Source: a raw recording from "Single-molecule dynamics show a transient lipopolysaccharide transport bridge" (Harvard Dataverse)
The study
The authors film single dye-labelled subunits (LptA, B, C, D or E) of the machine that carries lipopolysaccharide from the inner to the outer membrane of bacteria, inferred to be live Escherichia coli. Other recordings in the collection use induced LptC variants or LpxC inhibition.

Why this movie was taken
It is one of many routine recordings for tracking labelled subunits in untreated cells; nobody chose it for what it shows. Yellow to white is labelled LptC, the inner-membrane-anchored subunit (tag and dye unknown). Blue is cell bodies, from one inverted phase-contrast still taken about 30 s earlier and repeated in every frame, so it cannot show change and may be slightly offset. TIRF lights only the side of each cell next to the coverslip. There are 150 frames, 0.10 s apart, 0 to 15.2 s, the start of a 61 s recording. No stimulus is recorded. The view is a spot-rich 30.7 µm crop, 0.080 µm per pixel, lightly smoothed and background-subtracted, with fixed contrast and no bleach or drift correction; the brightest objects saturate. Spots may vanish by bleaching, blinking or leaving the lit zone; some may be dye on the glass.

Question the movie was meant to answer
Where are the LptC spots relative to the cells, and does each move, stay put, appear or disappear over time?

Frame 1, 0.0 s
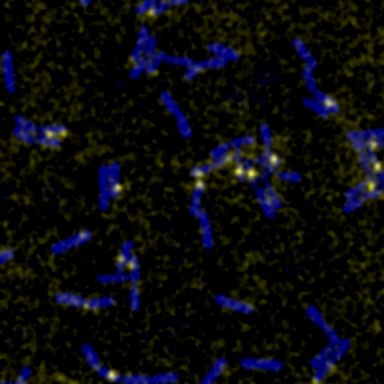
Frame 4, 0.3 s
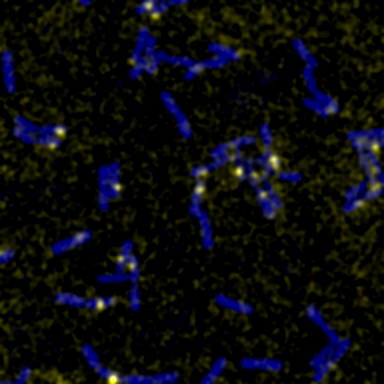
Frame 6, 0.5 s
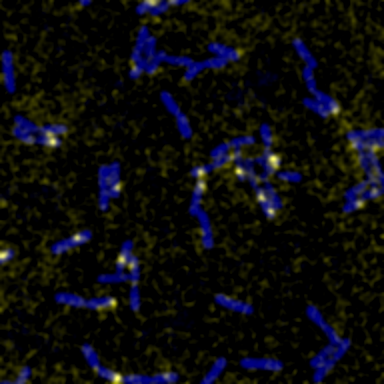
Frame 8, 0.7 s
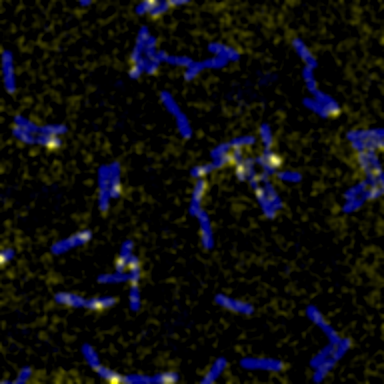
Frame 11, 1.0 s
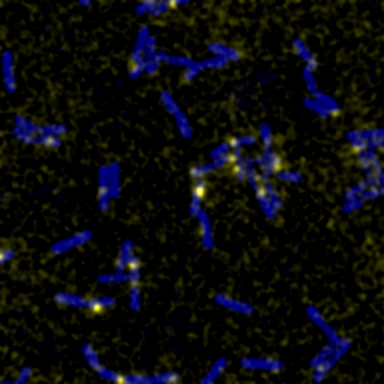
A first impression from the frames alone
One LptC site is never lost in 15 s while the field bleaches. The notes measured signal here in all 150 frames, mostly within about 0.1 µm, while visible spots elsewhere fell by about half. The signal dims and recovers repeatedly, so one unbleached static dye is a poor fit. Guesses: repeated capture of LptC at a long-lived LptD/LptA site, several copies held together, or an aggregate. A stable export site that exchanges its LptC would matter most for how the bridge turns over.

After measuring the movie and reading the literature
Steady spot with passing neighbours can mimic exchange
One glowing spot beside a bacterium stays lit for all 15 seconds, but its flicker is better explained by one fixed light source with moving LptC molecules pausing next to it than by one docking site that keeps swapping its LptC, although this movie alone cannot settle it.

What cannot be tested comes first. The fixed light source cannot be identified without a second colour or unlabelled cells, and its final bleaching cannot be followed beyond 15 s. The source paper could not be opened.

LptC moves in the inner membrane and should stop when joined to the bridge that carries LPS outwards. A place always holding an LptC while molecules come and go would be a durable export site. The first reader saw a candidate beside a small group of cells.

The observation holds for this one site: lit in 150 of 150 frames, no net decline, repeated dimming and recovery. Of 19 spots present in the first second, it alone was never lost.

The proposed exchange is not supported. The dimmest frames show a narrow spot in one place throughout. If the site were filling and emptying, extra light should appear on that place. With saturated pixels masked, the extra light in 4 of 4 bright episodes is centred 0.14-0.29 um away, at four different places; at the usable control site whose brightness changes on the spot, it is about 0.03 um away. Variation around the spot is twice as strong on one side as on the other. A site with single occupancy and turnover should also leave gaps, and none occur.

The evidence is not one-sided. Saturation and the removal of saturated frames reduce apparent variation on the spot. Simulations with the same clipping show that low central variation is a weak sign alone: 47% of on-site runs gave it, although none of 60 gave a dip as deep as the one seen, against 30 of 60 runs with visitors. A spread measure less affected by clipping is equal on and beside the spot, between the two models. Extra light is 1.3-2 times commoner at this cell end than elsewhere in the cell, and one episode is stationary for 1.3 s. Grouped sites within 0.3 um therefore remain possible, but stays above threshold of 2.6-3.9 s occur elsewhere in the field.

The likeliest account, about 75%, is one fixed, unbleached emitter overlapped by ordinary mobile LptC. Averaging or projection did not create the lit site, which is visible in single frames; smoothing, diffraction blur and display clipping do make separate sources look like one fluctuating source, and choosing the longest-lived spot favours a survivor. All 5 other movies contain sites never lost in 15 s; displaced extra light is suggested in 1 of them.

Nearest paper opened: PMC3774629, on immobile surface-bound dye in live-cell TIRF. What remains here is one example, not a new biological result.

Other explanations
1. Repeated LptC capture at one long-lived site, or at tightly grouped sites within about 0.3 um, 12%. For: excess signal after floor subtraction is about 1.3-2 times that elsewhere in the cell (about 40 against 19-31); a stationary 1.3 s episode ends within one frame; p50-p10 does not dip on the spot. Against: single occupancy with turnover should leave gaps, and 0 of 150 frames are dark; 4 of 4 episodes are off the floor and at different places; above-threshold stays of 39, 33, 32 and 26 frames occur elsewhere in the field.
2. Cluster or aggregate of several labelled copies, 9%. For: no gaps, and some on-spot change allowed. Against: no net loss of floor, which is near other individual spot brightness (75th percentile 149).
3. One blinking or brightness-varying dye, 3%. Against: displaced added light and lopsided SD.
4. Drift, repeated frames or display, 1%. No identical neighbouring frames; floor position steady.

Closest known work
PMC3774629 (opened in passages) is the nearest paper opened: dye bound to the substrate gives immobile spots in live-cell single-molecule TIRF, which cannot simply be discarded because real molecules may also be immobile; dye bleaching times about 1.4-41 s. Same: immobile spots of uncertain identity among mobile membrane proteins, lasting times that make 15 s ordinary. Different: mammalian EGFR, other dyes, no visitors overlapping a fixed spot. Left as new: only this one example, not a biological result.
PMC10842706 (source; could not be opened): same data; content not verified.
PMC8727689 and PMC9972910 (search abstracts only): Lpt complex stability and LptC's role; no single-molecule exchange in what was shown.
PMC13742822, PMC12738788, PMC13181209 (opened by keyword): nothing relevant found.

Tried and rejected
Stepwise level fitting: not done, 49 of 150 frames saturate. Flicker strength alone: rejected, since sites in other2 and other7 flicker as much. 'SD lowest on the spot' as a decisive test: downgraded, because discarding saturated frames clips the core and on-site simulations gave core below ring in 47%. My earlier 0.2 um offset for frames 27-39 came from an unsafe two-emitter fit with an assumed floor; the saturation-masked value is 0.14 um. Drop in two-emitter residual on adding a floor (15.7 to 10.7): one extra term, supportive only. A steady LptE spot with bright neighbours (other6 34,172) also gives core below ring (24 against 57), as a fixed emitter should. The second on-site control, other7 (309,98), failed for the brightest frames (fit sigma 6.0, background at its bound) and shows a 0.08 um offset at mid level, so the displacement control rests on 1 site. Several never-lost sites in other2 and other4 lie in the halo of a saturated object and are not evidence. A check crashed partway and was rerun.

